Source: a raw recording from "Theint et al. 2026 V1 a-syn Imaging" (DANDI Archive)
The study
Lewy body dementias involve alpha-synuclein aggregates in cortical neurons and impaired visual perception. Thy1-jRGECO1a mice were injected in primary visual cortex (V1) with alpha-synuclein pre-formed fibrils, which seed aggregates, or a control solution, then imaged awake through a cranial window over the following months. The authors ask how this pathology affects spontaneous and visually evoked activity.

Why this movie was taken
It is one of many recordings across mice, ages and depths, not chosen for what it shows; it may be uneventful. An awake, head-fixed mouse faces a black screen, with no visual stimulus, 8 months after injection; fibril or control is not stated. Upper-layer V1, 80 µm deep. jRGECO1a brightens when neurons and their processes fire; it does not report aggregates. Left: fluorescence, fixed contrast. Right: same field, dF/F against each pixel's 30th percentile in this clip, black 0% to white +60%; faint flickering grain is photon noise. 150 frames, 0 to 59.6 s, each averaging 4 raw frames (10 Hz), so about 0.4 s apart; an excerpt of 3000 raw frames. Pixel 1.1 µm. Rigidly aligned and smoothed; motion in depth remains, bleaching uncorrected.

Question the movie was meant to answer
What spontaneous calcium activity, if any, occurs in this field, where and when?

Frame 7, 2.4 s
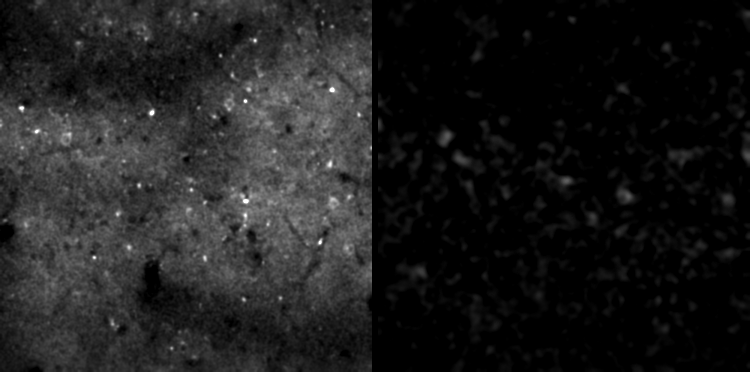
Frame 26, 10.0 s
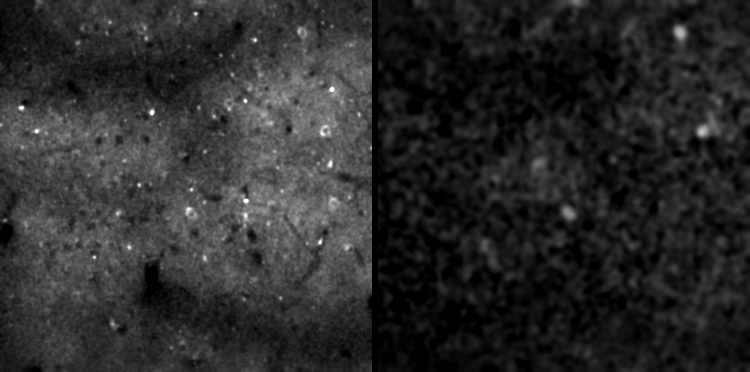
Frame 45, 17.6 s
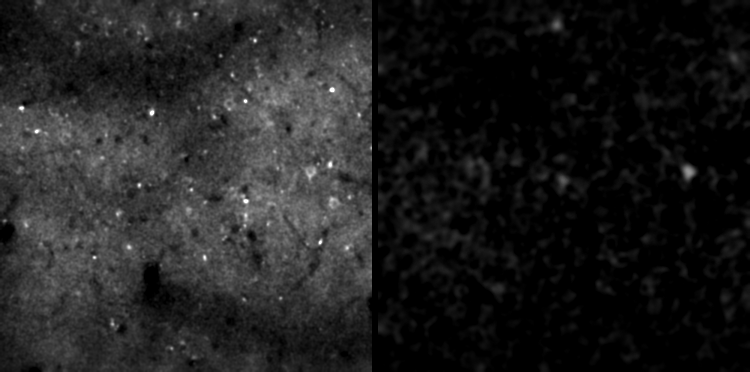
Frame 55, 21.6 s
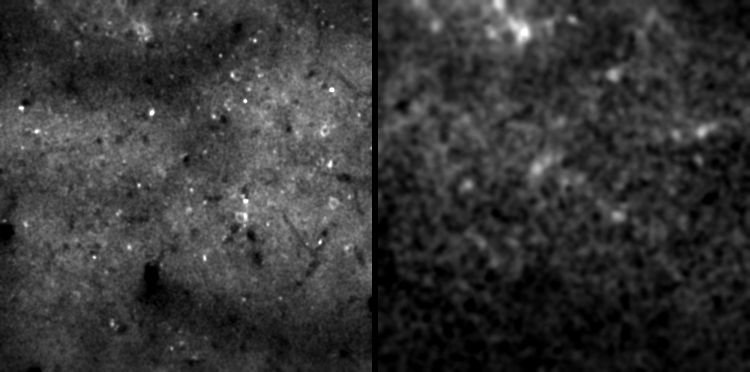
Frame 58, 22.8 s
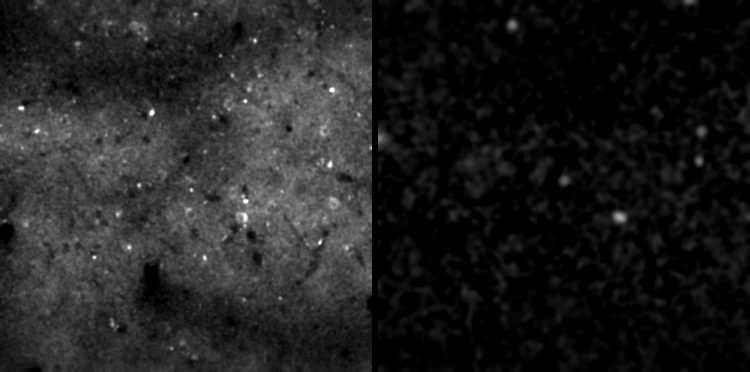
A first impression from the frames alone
One branched process appears to be re-lit at 1.2–2.0, 16.8, 48.0 and, in part, 59.6 s. Seen: the compact source at 1.6 s, a bright node with thin branches at 16.8 s and the branched structure noted at 48.0 s lie at about the same place. The short oblique line above the node at 16.8 s seems to return on the same track at 59.6 s. The notes linked only 1.2–2.0 s with 48.0 s. Inference: this is one dendritic arbor, perhaps the tuft of a cell whose soma is outside the plane. Sometimes the whole branching pattern lights up (16.8, 48.0 s) and sometimes only a node or one branch (1.6, 59.6 s). That would mean global and branch-restricted calcium events in one tree during rest. A soma burst spreading variably, or slight depth motion changing which branches are in plane, could also produce it.

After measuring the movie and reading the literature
Two flashing process groups, not one branched process
In a resting mouse's visual cortex, four brief flashes read as one branched nerve process come from two groups of fine processes that light apart in three of four events, and no branch was shown to fire alone; whether the two groups join outside the imaged plane was not tested.

The test that would settle this, tracing the processes to a soma in a z-stack or over the other 2400 raw frames, could not be run. What the pixels show is narrower than the first reader's claim.

Four flashes occur in the lateral field. An oblique node with thin branches (A) lights in three: 1.2-2.0 s, weakly at 16.8 s, and 48.0 s. Its patterns match across events beyond the 99.9th percentile of frame pairs, though at 16.8 s a fixed trace gives only 3.2 sd. A line above it, with a segment to the right and a vertical one (B), lights in two: 16.8-17.2 s and 59.6 s, the line on the same track. A and B light together in one of four events.

They do not behave as one unit. With the 16.8 s proportions, B should have risen by 39-63% when A was strongest at 48.0 s; it was -1.8%. When B returned at 59.6 s, A was dark (-7.1%). Two neighbouring cells is the simplest reading, but it is inferred. One neuron with separable sub-trees is not excluded: the line points at the node, and their joint event is not well explained by field-wide recruitment, since A joins two and B one of eleven such rises. Chance would produce one coincidence in 11% of draws.

No branch-restricted event is shown. At 1.2-2.0 s the lower branch is 5.9% (z 3.5) against 7.6-9.7% predicted by scaling the later event, a deficit of 0.8-1.8 standard errors; left and upper branches fit scaling but are near noise. So a modest local difference is neither shown nor ruled out. At 59.6 s the right segment is lit with the line (13.6%, 13.1%), while the vertical one is under 2 sd, and the clip ends there, so completeness cannot be judged.

Could processing have made this? Averaging four raw frames into 0.4 s, and smoothing, can merge near-simultaneous flashes into apparent co-firing and hide their order. The excerpt leaves 3 A and 2 B events and truncates the last. Neither would place flashes repeatedly on the same tracks. A few display pixels in the area saturate (110 over all frames). Rigid shift did not follow the traces, but depth was not measured.

A re-lighting process was clear in one of five other movies, same mouse at 40 um; this pair was not located elsewhere. Mostly whole-tuft transients with under 3% branch-specific events are known in awake V1 (PMC6974354); nothing new remains beyond further examples. The source paper could not be opened, and treatment is unknown, so this says nothing about pathology.

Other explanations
1) One neuron with sub-trees that fire separately (first reader's idea in its surviving form). FOR: line aims at the node; joint E2. AGAINST: B silent in E1 and E3 and A silent at E4; branch-specific events were under 3% in awake V1 L5 tufts. No parent soma or junction seen, so not excluded. About 10%.
2) One tree with depth motion choosing what is in plane. AGAINST: traces do not follow shift or image-match proxies and fixed puncta change by no more than 16%. But true z was not measured. About 7%.
3) Within A, branch-restricted activity in E1. A lower-branch deficit of 0.8-1.8 se depending on window neither shows nor excludes it; mask projection gave 0.22 for branches vs 0.49 for node, but that mask was selected on frame 121 and the decay frame 122 shows the same imbalance (0.18 vs 0.36).
4) Axons, or a small soma at A's node. Node is an oblique streak about 15-20 px long; not settled. About 8%.
5) Noise or display scaling. Recurrence at fixed places rejects it for A and for B at 43-44; frame 150 is the weakest. About 5%.

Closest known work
Nearest: PMC6974354 (opened), Francioni 2019, awake mouse V1, L5 tufts. Same: tuft transients in darkness without stimulus, sibling branches together (r 0.92), branch-specific events under 3% and smallest in amplitude, about 40% of somatic events attenuate toward the tuft. Differs: identified cells, GCaMP6, 120 Hz, no injection. Left as new here: nothing beyond two more recurring processes with jRGECO1a.
PMC6821494 (opened), Kerlin 2019, motor cortex: most dendritic transients coincide with global events, with rare independent branch events; task, reconstructed cells and 3D motion correction differ.
PMC6181368 (opened): Thy1-jRGECO1a lines label L2/3 and, typically more, L5; indicator accumulates in lysosomes. No dendritic comparison in the passages read.
PMC8643497 (opened): fibril-seeded S1, L2/3 cells, raised spontaneous activity; no dendritic calcium in the passages read.

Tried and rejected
Node-restricted firing in E1 from masks cut on frame 121: dropped as evidence, selection bias and same imbalance in frame 122. 'E2 is a shared population event' as the reason for A-B coincidence: weakened, A joins 2 and B 1 of 11 rises. Segment correlations as evidence of unity: weakened, they mostly vanish with the events left out. Depth/shift: no correlation found, proxies only. The blob at (29,305) fires with A at frame 121 but alone at frame 34 (z 6.24), so it can fire independently of A.

